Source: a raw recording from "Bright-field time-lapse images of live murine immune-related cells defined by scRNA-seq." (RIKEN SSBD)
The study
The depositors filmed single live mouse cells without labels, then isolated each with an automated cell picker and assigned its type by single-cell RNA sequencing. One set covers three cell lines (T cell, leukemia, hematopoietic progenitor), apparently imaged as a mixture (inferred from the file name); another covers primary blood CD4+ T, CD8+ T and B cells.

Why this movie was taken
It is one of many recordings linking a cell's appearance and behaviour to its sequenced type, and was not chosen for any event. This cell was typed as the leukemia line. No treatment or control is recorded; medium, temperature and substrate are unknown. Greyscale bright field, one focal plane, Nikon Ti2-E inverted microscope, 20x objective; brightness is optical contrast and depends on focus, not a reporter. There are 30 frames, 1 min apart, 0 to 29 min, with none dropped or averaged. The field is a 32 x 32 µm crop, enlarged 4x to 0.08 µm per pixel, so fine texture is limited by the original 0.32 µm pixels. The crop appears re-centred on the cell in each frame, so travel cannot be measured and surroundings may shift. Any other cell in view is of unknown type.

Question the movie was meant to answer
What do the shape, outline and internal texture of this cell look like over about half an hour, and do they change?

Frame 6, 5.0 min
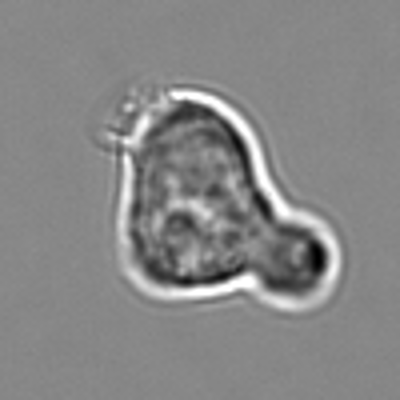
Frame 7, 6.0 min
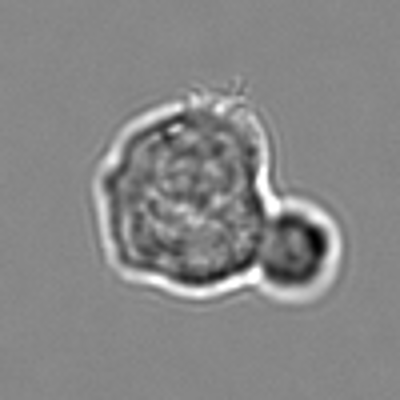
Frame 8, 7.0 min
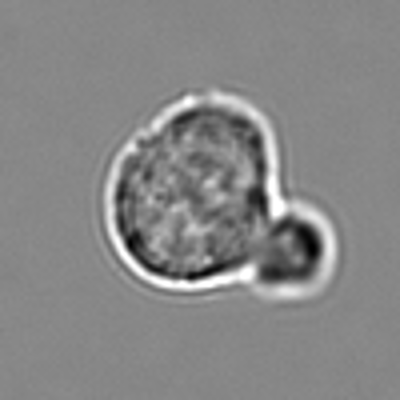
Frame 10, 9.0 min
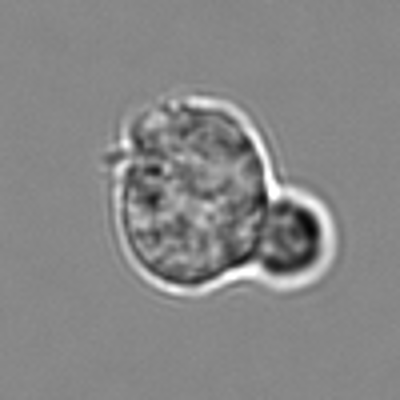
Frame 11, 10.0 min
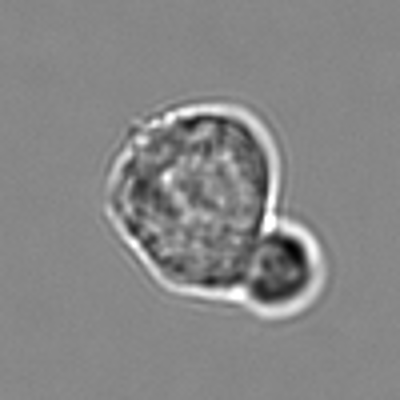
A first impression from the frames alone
Ruffles may travel round the edge in one direction, again and again, toward the cleft side. The notes describe stepping only for 11-14 min. By eye, relative to the lobe, the main active site shifts the same way (clockwise as displayed) in several separate episodes: 5 to 6 min, 8 through 9-10 to 12 and then 14 min, 17 to 18 min, 19 through 20 and 21 to 22 min, and 28 to 29 min. Activity then reappears near the far pole, as at 19 min. Exceptions are small backward steps at 12-13 and 22-23 min, and a tuft that stays put between 6 and 8 min. Laterally travelling actin waves are known in other cell types. A repeated one-way wave that resets would be a hidden order in ruffling that otherwise looks random. Inference: an excitable actin zone may start near the front and spread to one side. One-minute sampling could alias independent events, and the apparent handedness could reverse if the image is mirrored.

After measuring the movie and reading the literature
Ruffles shift round cell edge; no proven direction
One leukemia cell keeps making ruffles at changing places on the part of its edge away from its small lobe; they sometimes seem to step clockwise, but in 30 one-minute frames this is not clearly more than shuffled frames give, and a fast or partial wave cannot be ruled out.

The missing tests come first. A travelling ruffle must be followed from one frame to the next, and at one frame a minute this cannot be done. A one-way bias can be tested, and it is not significant here, but the test would often miss a fast or partial wave.

The cell is a body with one small dark lobe, which I used as zero. Ruffles are plain on a broad arc about 120-300 degrees clockwise from it. This resembles the active front of a polarised leukocyte, but front, rear and actin are inferred.

Most of the reader's steps exist. The strongest site goes from 182 to 249 degrees between 5 and 6 min, from 148 through 190-198 to 263 between 8 and 12 min, and from 137 to 271 between 19 and 21 min. But it steps back from 21 to 24 min, and two or more sites are active in 10-22 of 30 frames, depending on threshold. An apparent wave may be different sites taking turns to be strongest. Calling rises 'waves' and falls 'resets' also builds in the pattern: reader-style coding gives seven rising runs, and shuffled order gives 7.1.

Comparing clockwise with anticlockwise displacement between successive frames gives a small clockwise excess (0.14, shuffle SD 0.10, two-sided p 0.18). Matching each site to its nearest successor gives 28 steps against 27. In favour of the claim, the strongest site's small steps lean clockwise, 11 of 15 at the loosest threshold (one-sided p 0.026; 0.053 and 0.092 at stricter ones), and the lab-frame excess reaches one-sided p 0.049. Planted complete waves of 25-40 degrees a minute are found 82-90% of the time, but only 60% at 65 and 5% at 90. Half-strength waves are found 13-23% of the time.

None of five other cells, three of them leukemia, shows a clockwise bias; one nominal hit is the opposite way. They lack a stable lobe reference, so this is a weak test of the lobe-based claim.

The lobe turns clockwise by about 35 degrees in 29 min, too slowly to make the steps. Duplicate frames and saturation do not explain the ruffles. The one-minute sampling could itself make separate or fast ruffles look like steps, and one focal plane hides ruffles above or below.

The record says nothing of this. Ruffles travelling round an immune cell's edge are known from microglia (PMC6705860). Only a repeated one-sided direction would be new, and one cell does not show it. Best reading: ruffles appearing at changing places on a broad arc in no fixed order, about 60% likely.

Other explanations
1) One-way wave that resets: about 12%. For: strongest-site steps 11 vs 4, positive lag-1 asymmetry. Against: two-sided p 0.18, balanced nearest-site steps, back-steps at 21-24 min, 0 of 5 other cells. A complete slow wave (25-40 deg/min) would probably have been seen (82-90%); a fast or partial one would often be missed.
2) Waves going both ways, or faster than the sampling: about 20%. Known edge ruffles have periods of seconds, so 1-min frames could alias them. Not testable here.
3) Turning or rolling of the whole cell: about 5%. The lobe angle went from about 31 to 65 deg in 29 min, about 1 deg/min against steps of 40-95 deg. The slightly stronger lab-frame bias fits some turning. Interior correlation was too noisy to exclude brief rolling.
4) Artefact of focus, crop or sampling: about 3% for the ruffles themselves (no duplicate frames, 0.2% saturated). Sampling as a source of apparent direction is rival 2.

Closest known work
Nearest: PMC6705860 (opened at passages). Crawling microglia show peripheral ruffles with about a 6 s period on a biased part of the leading edge; it states that ruffles travel around the cell periphery and likens them to the lateral membrane waves of Döbereiner et al. 2006 (not opened). Same: shifting ruffles on part of an immune cell's edge. Differs: fast imaging and kymographs; no repeated fixed handedness in the passages read.
PMC3305346 (opened at passages): Dictyostelium curvature waves run from front to back on roughly alternating sides, about 35 µm/min in non-adherent cells. Same: edge activity moving rearward. Differs: alternating sides, another organism.
PMC5736583 (opened at passages): clockwise migration and right-screw protrusion rotation in Dictyostelium. Same: handedness. Differs: 3D imaging, population statistics.
PMC5762918 (abstract only): travelling cortical waves in immune cells.
Left as new: only a repeated one-sided direction, which is not shown.

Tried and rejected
First roughness measure was dominated by bends at the lobe neck; replaced by halo-straightened texture. One script returned nothing; rerun in a check. Reader-style coding (p 0.009) rejected because I coded it unblinded and chose a 'main' site among several. The 11 vs 4 result is one of 12 related settings. The frame-to-frame nearness measure was withdrawn as evidence against waves after its control failed for fast waves. Interior rotation too noisy. In a check some top sites sit on the mask edge (314 deg), so that is a rough check.

